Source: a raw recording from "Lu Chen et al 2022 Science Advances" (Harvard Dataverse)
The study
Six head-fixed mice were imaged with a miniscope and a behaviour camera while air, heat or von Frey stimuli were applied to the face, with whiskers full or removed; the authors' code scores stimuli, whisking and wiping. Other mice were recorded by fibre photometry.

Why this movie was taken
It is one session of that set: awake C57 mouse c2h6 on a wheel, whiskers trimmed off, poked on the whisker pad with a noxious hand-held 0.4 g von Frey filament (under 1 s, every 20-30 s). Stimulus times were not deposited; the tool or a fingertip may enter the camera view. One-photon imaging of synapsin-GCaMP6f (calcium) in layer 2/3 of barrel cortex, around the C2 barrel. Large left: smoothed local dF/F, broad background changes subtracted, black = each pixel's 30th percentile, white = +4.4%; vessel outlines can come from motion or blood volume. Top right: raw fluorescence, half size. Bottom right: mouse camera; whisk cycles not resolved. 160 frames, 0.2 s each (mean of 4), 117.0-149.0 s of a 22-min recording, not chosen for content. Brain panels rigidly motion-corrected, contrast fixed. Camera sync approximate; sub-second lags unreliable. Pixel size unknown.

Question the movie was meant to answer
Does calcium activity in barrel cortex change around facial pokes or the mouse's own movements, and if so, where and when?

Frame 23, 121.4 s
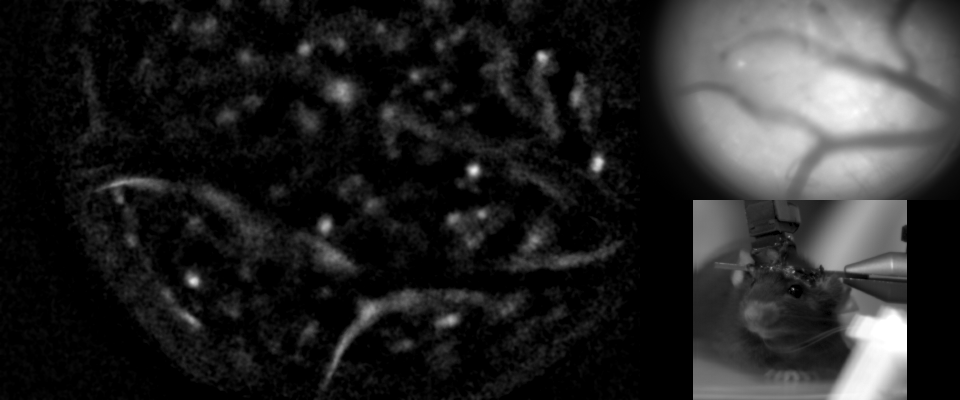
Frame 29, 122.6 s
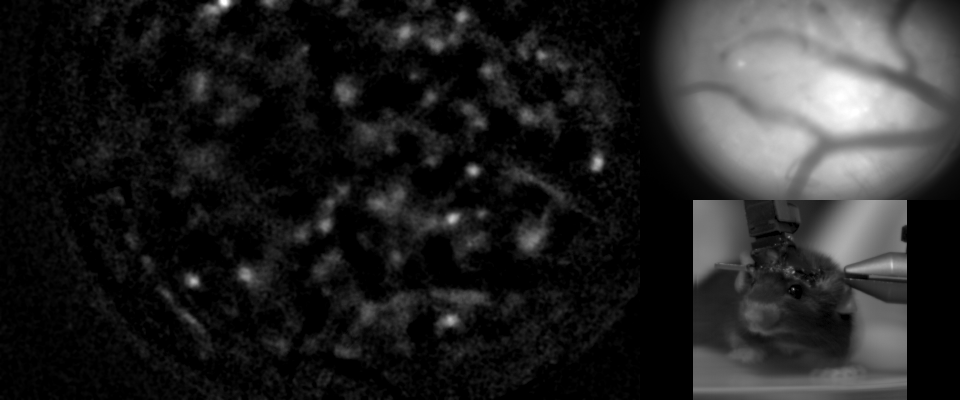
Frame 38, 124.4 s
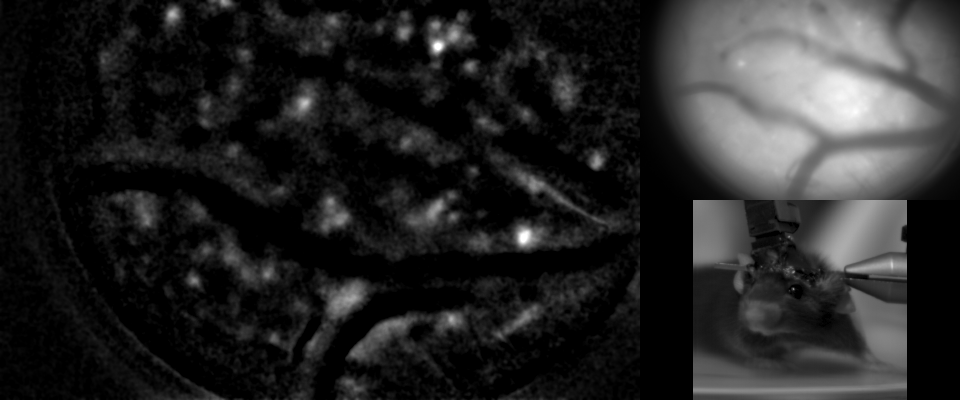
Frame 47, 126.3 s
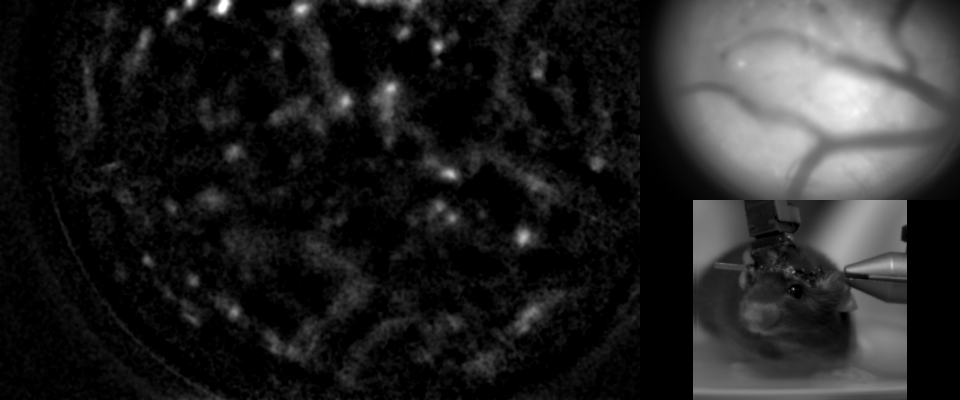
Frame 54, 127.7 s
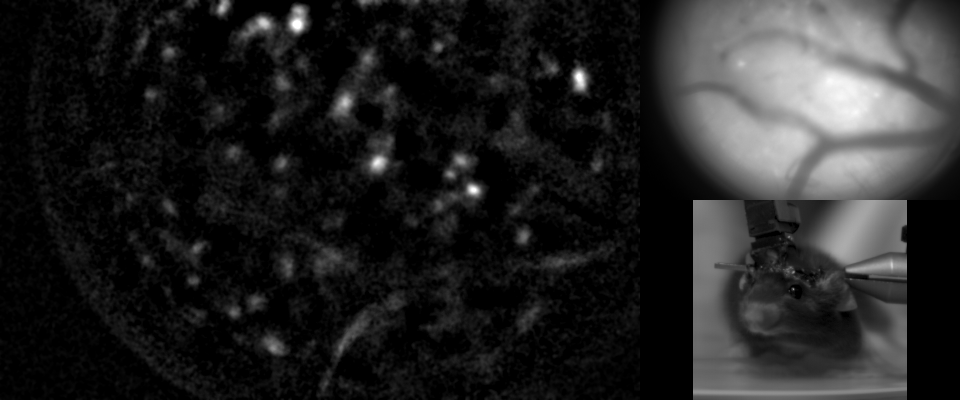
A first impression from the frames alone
Broad brightening after a poke is followed by arterial dilation; poke-free brightening is not. Frames: the raw rise peaking at 121.8 s precedes the largest dilation (about 125 s), and the rise peaking near 143.0 s precedes another (about 144.5 s). The poke-free rises near 134.5 s and 145.8 s are not followed by clear dilation; the branch is about 9% narrow at 133.9 s and narrows again by 147-149 s. Knowledge: neural activity tends to dilate surface arteries after a delay, while a narrow vessel absorbs less light and can brighten the raw signal optically. Inference: some poke-free rises may be largely optical and the post-poke rises more neural, so the sign of the following calibre change could separate them. Against it: dilation also occurred near 129.6 s without a poke, and part of the second rise is recovery from a dilation dip.

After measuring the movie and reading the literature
Pokes precede bigger vessel widening, not a clean sorter
In short clips from four mice, a surface vessel of the touch cortex widened by more than 3% after 8 of 9 brightenings that followed a face poke and after 2 to 4 of 15 clean poke-free ones, but some poke-free brightenings were also followed by widening and some widening began before the poke, so widening does not show which brightenings come from nerve cells.

Two tests come first because they limit the claim. A channel separating calcium from absorption could not be run: none exists. And in the reader's own movie the wording fails: two of three clean poke-free rises (126.9 and 134.3 s) are followed by about 8% branch dilation, against 12.9% and 5.0% after the pokes.

The vessel changes are real. Branch width runs 13.7-16.1 px against 0.1 px noise, two more segments of the same tree agree, and the upper vessel hardly moves. That it is an artery is inference.

Timing is mixed. After poke 1 the dilation follows the filament bend by about 1.3 s (20% onset). For poke 2 it began 2.1 s before the bend and was 84% done, after a large body movement at 139.1 s. The filament was near the face from 139.3 s, and light contact may have come before the bend; camera sync is approximate.

Across five movies from four mice, later dilation above 3% followed 8 of 9 post-poke rises. My first comparison, 8 of 23 poke-free, gave no significant difference, but 8 of those windows ran into the tool. Without them it is 4 of 15 (p=0.0008), or 2 of 15 with a second vessel choice (p=0.002), and adjustment for motion and starting width does not remove it. The reader's tendency therefore repeats. It is weaker than these values suggest: the exclusion was made afterwards, and once rises within 5 s of a press are dropped, 4 of 7 or 1 of 7 remain with p about 0.05. Half the presses are unremarkable when measured from the press itself. In c2h4 dilation was about 90% complete before each press and tracked movement.

The neural-versus-optical step is untested. Raw and width changes oppose each other in the main movie and c2h3, as absorption would give, but not for the chosen vessel in the other four movies. Narrowing accompanies 6 of 9 post-poke and 14 of 23 poke-free rises, so it does not separate them. Uneven brightening occurs in both kinds.

The best account is that the whole poke episode, including approach, startle and movement, dilates the vessel more than poke-free moments do. Movement-driven pial dilation is in print (PMC8802326; PMC7556878), as is calibre against apparent fluorescence (PMC12119086). What is left is a poke-specific component beyond movement, which needs the full recordings with stimulus times. The source paper could not be found in the index.

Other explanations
(A) Reader's reading, calibre sorts neural from optical rises: about 10%. For: pooled tendency above. Against: main-movie counterexamples; 1-4 of 7 cleanest poke-free rises still followed by >3%; source of light untested.
(B) Blood absorption gives the raw signal an opposite-signed part. For: 1-s changes of raw and width are opposed in the main movie (3 of 3 segments, r -0.64 to -0.69) and c2h3 (3 of 4 segments, -0.42 to -0.63; the fourth is +0.32). Against: the chosen vessel shows none in the other 4 movies (r -0.23 to 0.04, inside the shift null), and c2h5 intact has one segment at +0.66. In the main movie width explains 17% of raw variance. So likely (about 65%) in 2 of 6 movies, not general.
(C) Movement alone explains the tendency: about 40%. For: c2h4 motion-width r=0.81 at +1.2 s; post-poke rises have more motion, 1.57 against 1.06. Against: main-movie r only 0.24-0.37; adjustment leaves 3-5%, though the camera motion index is crude.
(D) Return from the poke dilation makes later poke-free rises look dilation-free: about 40% as a contributor.
(E) Brain motion or defocus: about 8%. Sharpness away from the branch does not follow width (r=0.07) but weakly follows raw (r=-0.25), and a sharpness minimum falls at 121.8 s, so motion may add to that rise.
(F) Local neural activity in the 143 s rise: possible. +10.7% lower right against +1.9% left, but the poke-free 134.3 s rise is also uneven (2.2 to 7.5%; CV 0.39 against 0.43), so unevenness does not favour pokes.

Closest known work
Nearest: PMC8802326 (opened, passages only): body motion and whisking dilate pial arteries in awake mice and can exceed stimulus-evoked changes. Same: movement-linked dilation in awake head-fixed mice. Differs: review, no face pokes, no miniscope GCaMP.
PMC12119086 (opened, passages only): predicts and measures vessel cross-section against apparent GFP fluorescence. Same: calibre against fluorescence. Differs: GFP control, V1 and ACC, no pokes.
PMC7556878 (opened, passages only): locomotion-evoked arteriole dilation in somatosensory cortex, little affected by manipulating pyramidal activity. Differs: two-photon, no pokes.
PMC4701020 (not opened; abstract opening): hemodynamics in rat S1 to innocuous and noxious stimuli.
Left as possibly new: only the comparison of poke and poke-free fluorescence rises by later calibre in this dataset.

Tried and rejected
My first pooled test (p=0.13-0.19) counted as poke-free 8 windows that met the tool; corrected in a check. Pooled Mann-Whitney p=0.012 dropped for ignoring movie grouping. Earlier claims withdrawn: that every large rise coincides with narrowing (5 of 6), that opposed raw and width changes hold generally (2 of 6 movies), and that uneven brightening favours neural signal at 143 s. A check was a script error. Vessels in other movies were chosen by eye for dilating most; the second choice shares one vessel in the two c2h5 movies, which are one mouse. Map correlations are mixed and include vessels. Could it come from processing? Averaging over 0.2 s and rigid motion correction cannot make 2-5 s width changes in one tree only; the half-size 8-bit raw panel clips some bright pixels (24 pixel-values in the mid-right patch, none lower right, frames 125-136), so that rise is slightly underestimated. The 32 s excerpt, two pokes per movie, is the main limit on the counts.

